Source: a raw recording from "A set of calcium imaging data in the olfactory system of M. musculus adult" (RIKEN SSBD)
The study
In vivo two-photon GCaMP imaging of the adult mouse olfactory system (sensory neuron cell bodies, their axon terminals in glomeruli, mitral/tufted cells), comparing activity during nasal airflow and during odors at several dilutions.

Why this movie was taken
It is one of many odor recordings, here propionaldehyde 1:1000 (dilution inferred from the file name), in a living, tracheotomized mouse with artificial sniffing, one cycle per 0.6 s (inferred). GCaMP3 reports calcium in mitral/tufted cells, probably their dendrites in glomeruli (inferred). Both panels show the same 509 x 509 µm field. Left: gray fluorescence. Right: dF/F against the mean of 48-53 s, blurred; black no change, red +30%, yellow +80%, white +150% or more, blue -25%, cyan -50%. 88 frames, 0.429 s apart, 3-frame running mean, from 39.9 to 77.3 s of an 81 s recording. Odor onset about 55 s is inferred, not recorded; offset is unknown. No motion or bleaching correction; single sniffs are not resolved, and flicker or banding may be aliasing.

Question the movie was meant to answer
Does the calcium signal change around the presumed odor time, where in the field, in which direction, and for how long?

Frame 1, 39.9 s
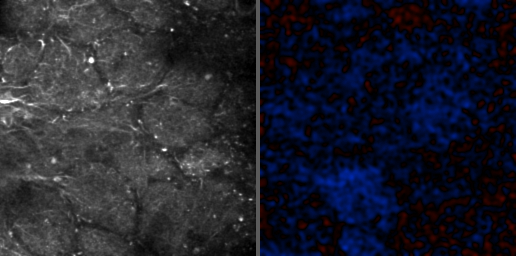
The labelled cells are mitral and tufted cells, the output neurons of the olfactory bulb. Their dendritic tufts probably fill the rounded, mottled territories, roughly 100 µm across, which fit glomeruli; the dark seams between them are probably vessels and unlabelled juxtaglomerular cells. The bright strands crossing them are labelled neurites of uncertain type.

From other work, each glomerulus collects axons from sensory neurons expressing one odorant receptor. These axons release glutamate onto the tufts, while local interneurons restrain both the axon terminals and the tufts. Calcium, read by GCaMP3, therefore reflects excitation minus inhibition. Many sensory neurons also respond to airflow pressure, so sniffing alone can drive the bulb. Propionaldehyde should add receptor-specific input, exciting some glomeruli and perhaps suppressing others.

Now, about 15 s before the presumed odor, the bulb is in its pre-odor state, presumably driven by airflow alone. Calcium is near its later reference level, but modestly lower in a glomerulus-sized patch in the lower centre and more diffusely in one right of centre, and slightly higher in a small patch near the upper edge. Lower here means less than at 48-53 s, not necessarily inhibition: these glomeruli may drift in activity between sniffs, though slow tissue movement could contribute. The fine speckle is mostly noise.

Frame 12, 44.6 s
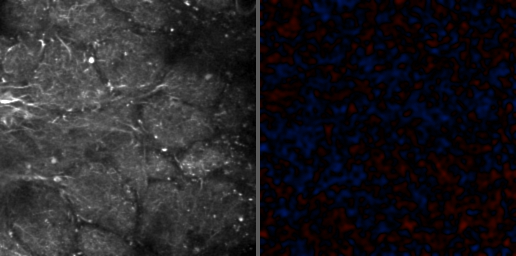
The bulb stays in its pre-odor state, and its glomeruli are fluctuating weakly around a steady calcium level rather than responding to a stimulus. The deficit in the lower-centre glomerulus is almost gone by 40.8 s. A smaller patch below it, at the lower edge, and the diffuse one right of centre come and go until about 43 s, then fade. The small excess near the upper edge has also gone. A faint rise below centre at 43.8 s has mostly dissolved by 44.6 s, so I would not call it a response.

Because these patches recover at different times, they probably reflect local changes in input: mitral/tufted tufts within a glomerulus share sensory axons and local inhibition, so their calcium can vary together. Airflow-driven input is one likely source, but single sniffs are not resolved and aliasing could contribute. The neurites and glomerular borders hold their positions, making sideways movement a weaker explanation, though small focus shifts remain possible. These fluctuations set the background that any odor response must exceed.

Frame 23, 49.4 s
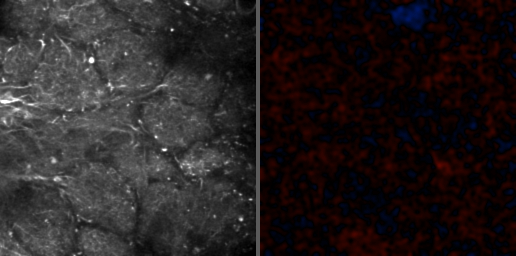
The bulb remains in its pre-odor state, and single glomeruli keep fluctuating by a few percent in both directions. The round glomerulus right of centre dips by about 4% at 46.3-46.8 s, overshoots to about +3% at 48.1 s and is level again within a second. A patch at the left edge rises by about 5% at the same time. The lower-left glomerulus dips weakly around 48.5 s and recovers by 49.4 s. A small glomerulus at the upper edge is about 5% up at 46.3-46.8 s, then about 7% down at 48.5 s, and stays low.

Several of these changes follow single territories while their neighbours stay near reference, which fits mitral/tufted tufts sharing one set of sensory axons and local inhibition. A dip could mean weaker airflow-driven input or stronger inhibition; calcium alone cannot separate them.

The faint, field-wide rise at 49.4 s, only about 1%, follows no glomerular borders, so shared drive, focus drift or aliasing could explain it. None of this indicates an odor response.

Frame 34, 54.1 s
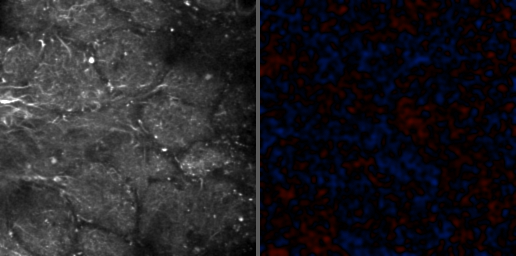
The bulb is still in its pre-odor state just before the presumed onset, with mitral/tufted calcium close to baseline. The small upper-edge glomerulus leaves its low period between 49.4 and 50.2 s, is modestly above reference from about 51 to 53 s, and is nearly level by 54.1 s. Some of that excess is expected, because its own dip lowers the reference mean, but the quick recovery confined to one territory fits a brief change in shared sensory drive or local inhibition.

The faint field-wide rise reverses: most of the field is slightly below reference at 51.9-52.4 s, then returns to a mixed pattern. Since this swing ignores glomerular borders, slow focus movement or aliasing is at least as likely as a common neural drive.

At 54.1 s part of the round glomerulus right of centre is weakly raised. This is no larger than earlier fluctuations, so it cannot yet be called an odor response; it would need to grow or persist.

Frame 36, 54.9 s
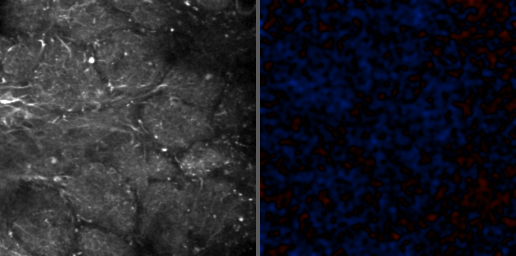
The bulb still shows no odor response; at the presumed onset, mitral/tufted calcium dips slightly across most of the field. The weak rise in the round glomerulus right of centre shrinks by 54.5 s and is gone by 54.9 s, so it was another brief fluctuation. Loss within about 0.8 s is compatible with a short input ending and GCaMP3 calcium signals decaying, though the running mean blurs the timing.

The dip crosses glomerular borders and is clearest in the upper-left and central territories, while parts of the right margin stay faintly raised. Odor-evoked suppression could spread widely through interneurons, but a similar dip occurred at 51.9-52.4 s, before the presumed odor. Shared airflow drive, a small focus tilt or aliasing is therefore at least as likely. Propionaldehyde may not have arrived yet: it must still reach the mucus and activate sensory neurons before their axons can excite these tufts.

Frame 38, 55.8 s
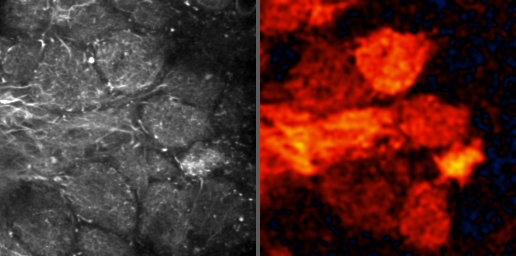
The odor response now begins: mitral/tufted cells in a subset of glomeruli are strongly excited, just after the presumed onset. By 55.4 s calcium is rising in the fibrous middle-left territory, the small bright glomerulus on the right and the one below it. By 55.8 s these reach about +40%, +55% and +20%, the large upper glomerulus has jumped to about +35%, a territory in the upper-left corner to about +25%, and the round one right of centre has joined at about +25%. The upper-left and lower-centre glomeruli rise only to +10-15%, while the right margin stays near reference.

Sharp glomerular borders and graded amplitudes fit receptor-specific sensory axons releasing glutamate onto the tufts, and far exceed earlier fluctuations of a few percent; focus drift would not select glomeruli this way. Differing onsets may reflect odor sensitivity or local inhibition, but line-by-line scanning could make lower areas appear earlier, and the running mean blurs timing. The lower-centre glomerulus is about 4% low at 55.4 s before its weak rise. Two other propionaldehyde trials of this field show it rising at once, so a consistent early inhibition is unlikely.

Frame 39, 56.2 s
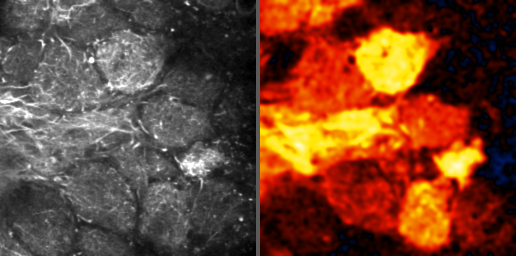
The odor response is still building, and the glomeruli are separating into strong and weak responders. Mitral/tufted calcium in the large upper glomerulus more than doubles its increase to nearly +90%. The fibrous middle-left territory reaches about +80%, the small bright glomerulus on the right about +100% with a core near +130%, and the one below it climbs from about +20% to +55%. A territory in the upper-left corner is at about +50%. These territories also brighten in the raw fluorescence.

The round glomerulus right of centre gains much less than in the previous step, reaching about +33%. GCaMP3 saturation is unlikely at that level, so its excitation may already be weakening after a strong first burst, through falling receptor drive or local inhibition. The upper-left and lower-centre glomeruli keep rising modestly, the lower-left one lifts to only about +8%, and the small one at the left edge stays near reference.

Short neurites at the inner end of the fibrous territory rise with it, suggesting they belong to the same activated cells. Continued growth fits repeated sniffs adding glutamate release and calcium entry faster than calcium is cleared, though the running mean stretches the rise.

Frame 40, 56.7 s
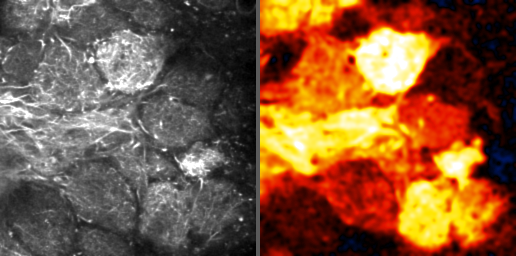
The odor response now recruits another glomerulus: mitral/tufted cells in the lower-right territory jump from about +15% to +60%, and their fine branching processes emerge in the raw fluorescence. Its left-hand neighbour was already active and climbs to about +90%. They share scan lines, so scan timing cannot explain the lag, and two other propionaldehyde trials of this field show the same order. The newcomer's sensory neurons may be less sensitive to propionaldehyde or sit where the odor arrives later; alternatively, early inhibition may delay its tufts. Because the running mean dilutes each new sample, the true onset was probably steeper.

The large upper glomerulus reaches about +135%, with its brightest parts at the display limit, and the upper-left territory gains to about +50%, showing that excitation is still accumulating. In contrast, the round glomerulus right of centre stays near +33%. Because a three-frame mean that stops rising has added no more than the near-baseline sample it dropped, its drive has probably already ended. The lower-centre glomerulus also gains little, at about +25%. A dim patch beside the small bright glomerulus remains slightly below reference; suppression is possible, but weak baseline fluorescence makes this uncertain.

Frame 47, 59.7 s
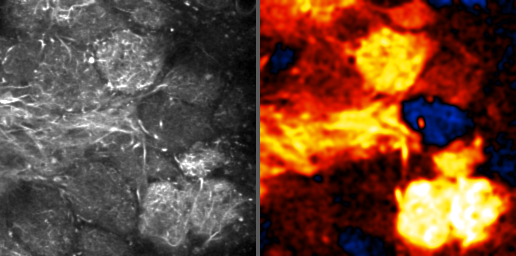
The odor response now splits: some mitral/tufted glomeruli stay strongly excited while others fall silent or are suppressed. The round glomerulus right of centre drops from about +33% to +7% at 57.1 s, passes below reference by 57.5 s, and sinks to about -10% by 59.7 s. Its whole interior dims while a small process within it stays in place and about 35% up, which argues against focus drift. The flip repeats in two other propionaldehyde trials of this field. Interneurons may inhibit its tufts, or their glutamate drive may fall below the pre-odor level; in other work, suppressed mitral/tufted calcium nearly always came with reduced glutamate input (PMC8059884), yet it survived block of presynaptic GABA-B inhibition (PMC8578712). The lower-centre glomerulus decays to just above reference.

The lower-right pair climbs to about +145% at 58.0 s, with much of it at the display limit, and eases to about +125%. The large upper, fibrous and small bright glomeruli peak earlier, at 56.7-57.1 s, and decline to roughly +75-85%. Sensory adaptation or growing inhibition could explain that decline. A territory beside the large upper glomerulus rises late and weakly, to just under +20%.

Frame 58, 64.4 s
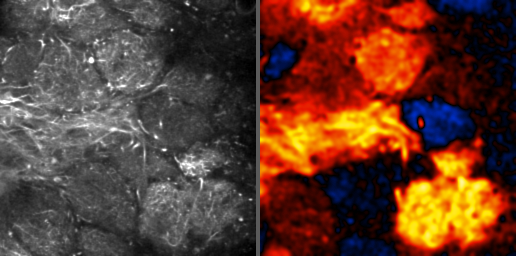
The odor response now enters a slow, uneven decline, with mitral/tufted glomeruli adapting at different rates. The lower-right pair falls from about +120% to +70%, and the large upper glomerulus from about +70% to +43%. The fibrous territory stays near +60-65%, so bleaching or a uniform loss of drive is unlikely. GCaMP3 signals normally fade within about a second once activity stops, so input probably continues, weakened by receptor adaptation or inhibition of sensory terminals. In anesthetized mice, habituation after 30 s of odor was traced mainly to the sensory neurons (PMC4585128).

The round glomerulus right of centre stays about 10-12% down, and the small left-edge one deepens from about -6% to -9%, which suggests maintained inhibition or a lasting loss of airflow-driven input. A patch at the lower edge is also about 8% down for most of the interval. The lower-centre glomerulus settles at reference.

The lower-left glomerulus, by contrast, rises from about +7% to nearly +20% by 61.4 s, holds for over a second, then fades to about +10% by 64.4 s. This exceeds its pre-odor fluctuations of a few percent, so release from inhibition or late receptor drive is likely, though the movie cannot tell which.

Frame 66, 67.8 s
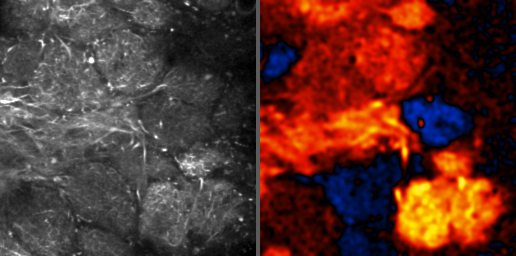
The odor response holds through most of this interval, then falls abruptly. Until about 67.4 s the fibrous, small bright and upper-left mitral/tufted glomeruli change little, while the large upper one and the lower-right pair decline slowly, so sensory drive probably continues against adaptation or inhibition. By 67.8 s, within one sample, the fibrous territory drops from about +60% to +42%, the small bright glomerulus from +63% to +49%, and the large upper one from +36% to +27%. The lower-right pair does not join: its left member stays near +65% and its right member near +50%.

The lower-centre glomerulus stays within about 2% of reference until 67.4 s and then falls to about -5%, just as its neighbours lose excitation. The round glomerulus right of centre stays about 12% down, and the small upper-edge one holds near +45%.

This timing could mark the odor leaving the nose, with calcium clearing as glutamate release ends. Two other propionaldehyde trials of this field fall within about half a second of the same time, which supports a timed odor offset over a chance fluctuation or focus shift. The uneven change also argues against bleaching.

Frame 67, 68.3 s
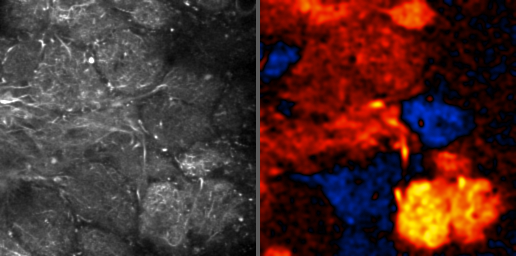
The odor response is now switching off in part of the bulb, as the further fall makes odor offset more likely than a passing fluctuation. In the fibrous territory, mitral/tufted calcium drops again, from about +42% to +24%. The large upper glomerulus falls to about +18% and the small bright one to about +30%. Loss over two successive samples fits glutamate release ending and calcium being cleared, with the running mean stretching the fall.

The lower-right pair, however, stays near +70% on the left and +50% on the right, and the small upper-edge glomerulus barely changes. Their sensory neurons may respond to lower residual odor, or their tufts may sustain firing through local excitation. This selectivity makes a field-wide loss of airflow drive or bleaching unlikely.

Short neurites at the inner end of the fibrous territory stay high, at +50-70%, the uppermost hardly changing, perhaps because they belong to other cells or clear calcium more slowly. The lower-centre glomerulus sinks a little further, to about -7%, so its dip accompanies the loss of excitation around it. The round and left-edge glomeruli remain 11-12% down, so their inhibition or lost input has not yet recovered.

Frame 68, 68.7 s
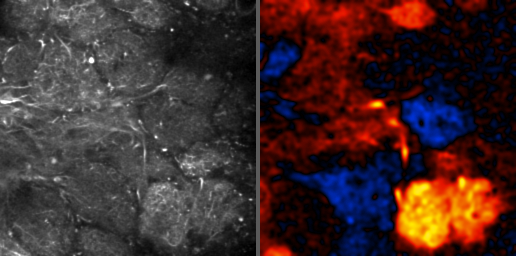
The large upper glomerulus has now switched off: its mitral/tufted calcium falls from about +18% to a speckled mix around reference. The fibrous territory drops to about +14% and the small bright glomerulus to about +18%. This is the third consecutive falling sample, and a three-frame mean spreads even an abrupt stop over three samples, so excitation probably collapsed within about a second, supporting odor offset.

The lower-right pair still holds, near +65% and +50%, and the upper-edge glomerulus declines to about +36%. Their persistence argues against a field-wide focus shift and fits residual odor acting on more sensitive receptors, or self-sustained firing. The lower-centre glomerulus, level until the collapse began, is now about 10% down. This offset-linked dip recurs in two other propionaldehyde trials, so it is a response of its own and fits lost weak odor drive unmasking inhibition or reduced input. The round and left-edge glomeruli stay 12-13% down.

The uppermost short neurite stays near +70% and the lowest near +60%, while the fibrous territory dims, weakening my earlier idea that they belong to the same cells; the middle one has partly declined. The lowest one runs toward the lower-right pair, so they may be dendrites of its cells.

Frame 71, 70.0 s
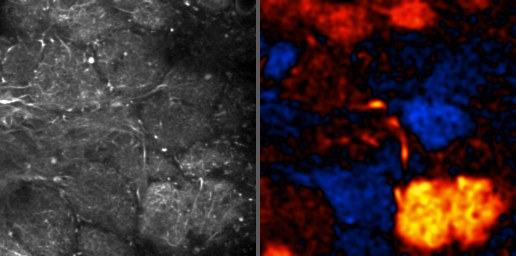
The odor response has finished switching off in most excited glomeruli, leaving a small set of mitral/tufted cells persistently active. The fibrous territory and the small bright glomerulus drop to about +4% by 69.6 s and then barely change. Their rapid fall therefore took roughly 2 s from 67.4 s, including running-mean blur, which fits lost glutamate input followed by calcium clearance.

The lower-right pair still holds near +67% and +55%, more than a second after its neighbours collapsed, and does the same in two other propionaldehyde trials. Sensitive receptors detecting residual odor or self-sustained firing remain possible; slow GCaMP3 decay alone would not give a plateau. Two glomeruli at the upper edge also stay raised, at about +30% and +15%, while the diffuse signal around them fades. The short neurites now stand out against quiet surroundings, strengthening the idea that they belong to still-active cells elsewhere.

The round and left-edge glomeruli are about 14% down and the lower-centre one about 9%, so suppression is slightly deeper than before the collapse. Tissue above the round one also slips about 6% below reference, perhaps through spreading inhibition or reduced airflow drive, though its diffuse border leaves focus drift possible.

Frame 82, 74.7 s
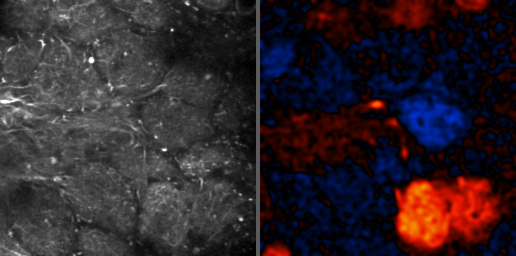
The persistent excitation is now running down, while suppression lifts in one glomerulus but not in others. In the lower-right pair, mitral/tufted calcium falls from about +67% to +42% in the left member and from +55% to +25% in the right. Separate rates suggest two glomeruli with different inputs. This decline over nearly 5 s is far slower than GCaMP3 clearance, so residual odor or self-sustained firing is probably waning. The lower two neurites dim over the same period, which supports a link to the pair without proving it, while the uppermost falls less. The upper-edge glomeruli also fade unevenly.

The lower-centre glomerulus recovers from about -9% to -5% by 73 s and to -3 or -4% by 74.7 s, whereas the round one stays about 13% down and the left-edge one, near -10%, shows no clear recovery. Suppression therefore seems to be set locally, not by one bulb-wide signal.

The fibrous territory creeps up again to about +9% around 73 s, then settles near +6%. That is small but above its pre-odor fluctuations of about 3%, so a weak after-response or slow focus drift could explain it. The upper-left one slips about 3% below reference, which is within its earlier range.

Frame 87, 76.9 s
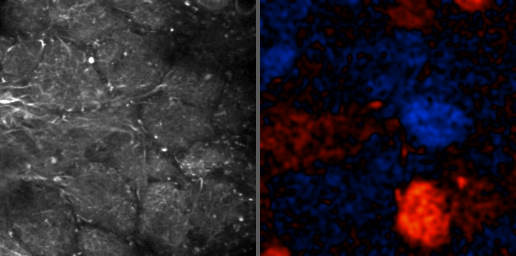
The sustained excitation is now ending in one of the two lower-right glomeruli, while its partner stays active. Mitral/tufted calcium in the right member falls from about +25% to +8%, mostly between 75.6 and 76.4 s, and then nearly levels off. The left member declines only from about +42% to +30%. After seconds of slow waning, this faster drop fits residual odor falling below that glomerulus's receptor threshold, or self-sustained firing collapsing. The difference between neighbours strengthens the case for two separate glomeruli.

A short process at the right member's upper edge stays near +25-30% as the tufts around it dim, so it may belong to another cell or clear calcium more slowly. The lowest neurite fades from about +20% to +10% alongside the right member, compatible with a link but not proof of one. The uppermost neurite, steady until now, falls from about +45% to +17%.

The round glomerulus remains about 12% down, so local suppression, like the left member's excitation, has lasted about 20 s. The fibrous territory stays near +5-6%, slightly above its pre-odor range.

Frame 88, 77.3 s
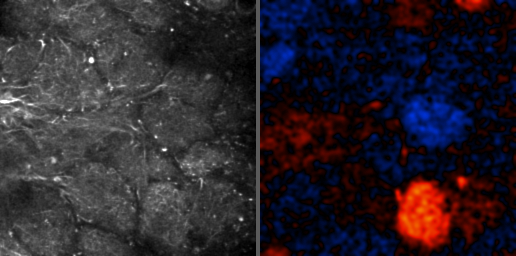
The bulb ends the movie still partly in its odor-evoked state. In the left member of the lower-right pair, mitral/tufted calcium is about +36%, and its slight gain is no larger than its recent sample-to-sample swings, so I would not call it renewed excitation. The right member stays near +7%, so its faster fall has levelled off. Continued activity in the left one, roughly 9 s after most excited glomeruli began switching off, exceeds GCaMP3 clearance and fits residual odor on sensitive receptors or self-sustained firing, which calcium cannot separate.

The lower-centre glomerulus moves from about 3% below reference to about 1% above it. One sample within baseline fluctuation cannot show a rebound, but its suppression has largely lifted. The round glomerulus remains about 12% down and the left-edge one about 14%, so their inhibition or lost airflow-driven input persists.

Overall, calcium changed just after the presumed onset, in both directions and glomerulus by glomerulus, lasting from a brief burst to over 20 s. Without a recorded offset, how much outlasted the odor remains uncertain, although two other propionaldehyde trials of this field collapse at nearly the same time and leave the same pair active.

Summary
Mitral/tufted cells read each glomerulus's sensory input, and local interneurons restrain them, so GCaMP3 reports the balance of excitation and inhibition. From 39.9 to 54.9 s, presumably under airflow alone, calcium only fluctuated by a few percent.

From 55.4 s several glomeruli were excited with sharp borders and graded strength. The lower-right member of a pair joined late, reaching +60% at 56.7 s. The large upper glomerulus and both pair members reached about +140-145%, partly at the display limit. The round glomerulus right of centre rose briefly to +33%, then stayed below reference from 57.5 s to the end, deepening from about -6% at 58 s to -14% at 70 s. A small left-edge glomerulus was also suppressed, by about 10-14% late on.

Excitation declined unevenly, probably through sensory adaptation or inhibition. From 67.4 to 69.6 s the fibrous, large upper and small bright glomeruli collapsed to near reference, which fits odor offset; the lower-centre glomerulus dipped to about -10% as they did. The lower-right pair waned slowly. Its right member fell to about +8% by 76.4-76.9 s, while its left member remained near +36% at 77.3 s.

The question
The movie answers the question partly. Calcium clearly changes at the presumed odor time: the field is near baseline at 54.9 s and strongly patterned by 55.8 s. Location and direction are clear too. At 59.7 s the upper, fibrous, small bright and lower-right glomeruli are raised and the round one is reduced; the left-edge one is clearly reduced by 64.4 s.

Duration varies: a burst in the round glomerulus that shows for about 1.5 s, probably under 1 s before smoothing, about 14 s in most strong responders, and over 21 s in the left member of the pair (68.7 and 77.3 s). Suppression in the round glomerulus lasts about 20 s. Two other propionaldehyde trials of the same field repeat the onset, the round glomerulus's flip, the collapse near 67-68 s and the pair's persistence, so the pattern is not a chance event. Odor timing is still inferred and there is no air-only control, so propionaldehyde as the cause and activity beyond offset remain unproven.

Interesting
1. The round glomerulus switches from excitation to suppression that outlasts most neighbouring excitation. Local inhibition, or glutamate drive falling below its airflow level, could explain this. In other work suppressed mitral/tufted calcium nearly always came with reduced glutamate input (PMC8059884), yet it survived block of presynaptic GABA-B inhibition (PMC8578712). I am confident of the sequence, less of the cause. Imaging glutamate and sensory terminals alongside mitral/tufted cells, with and without GABA receptor block, would separate these explanations.

2. The lower-right pair stays active after other glomeruli collapse, then its members separate. They may receive different receptors sensitive to residual odor, or sustain firing through local excitation. I am confident of the persistence and fairly confident they are two glomeruli. Dilution series with measured odor offset, plus terminal imaging, would test this.

3. Short neurites at the inner end of the fibrous territory stay bright at 68.7 s as it dims, then fade over the period when the pair wanes, the uppermost last. They may be dendrites of the pair's cells, or clear calcium slowly. I am fairly sure of the timing and unsure of identity. Single-cell labelling and tracing would settle it.

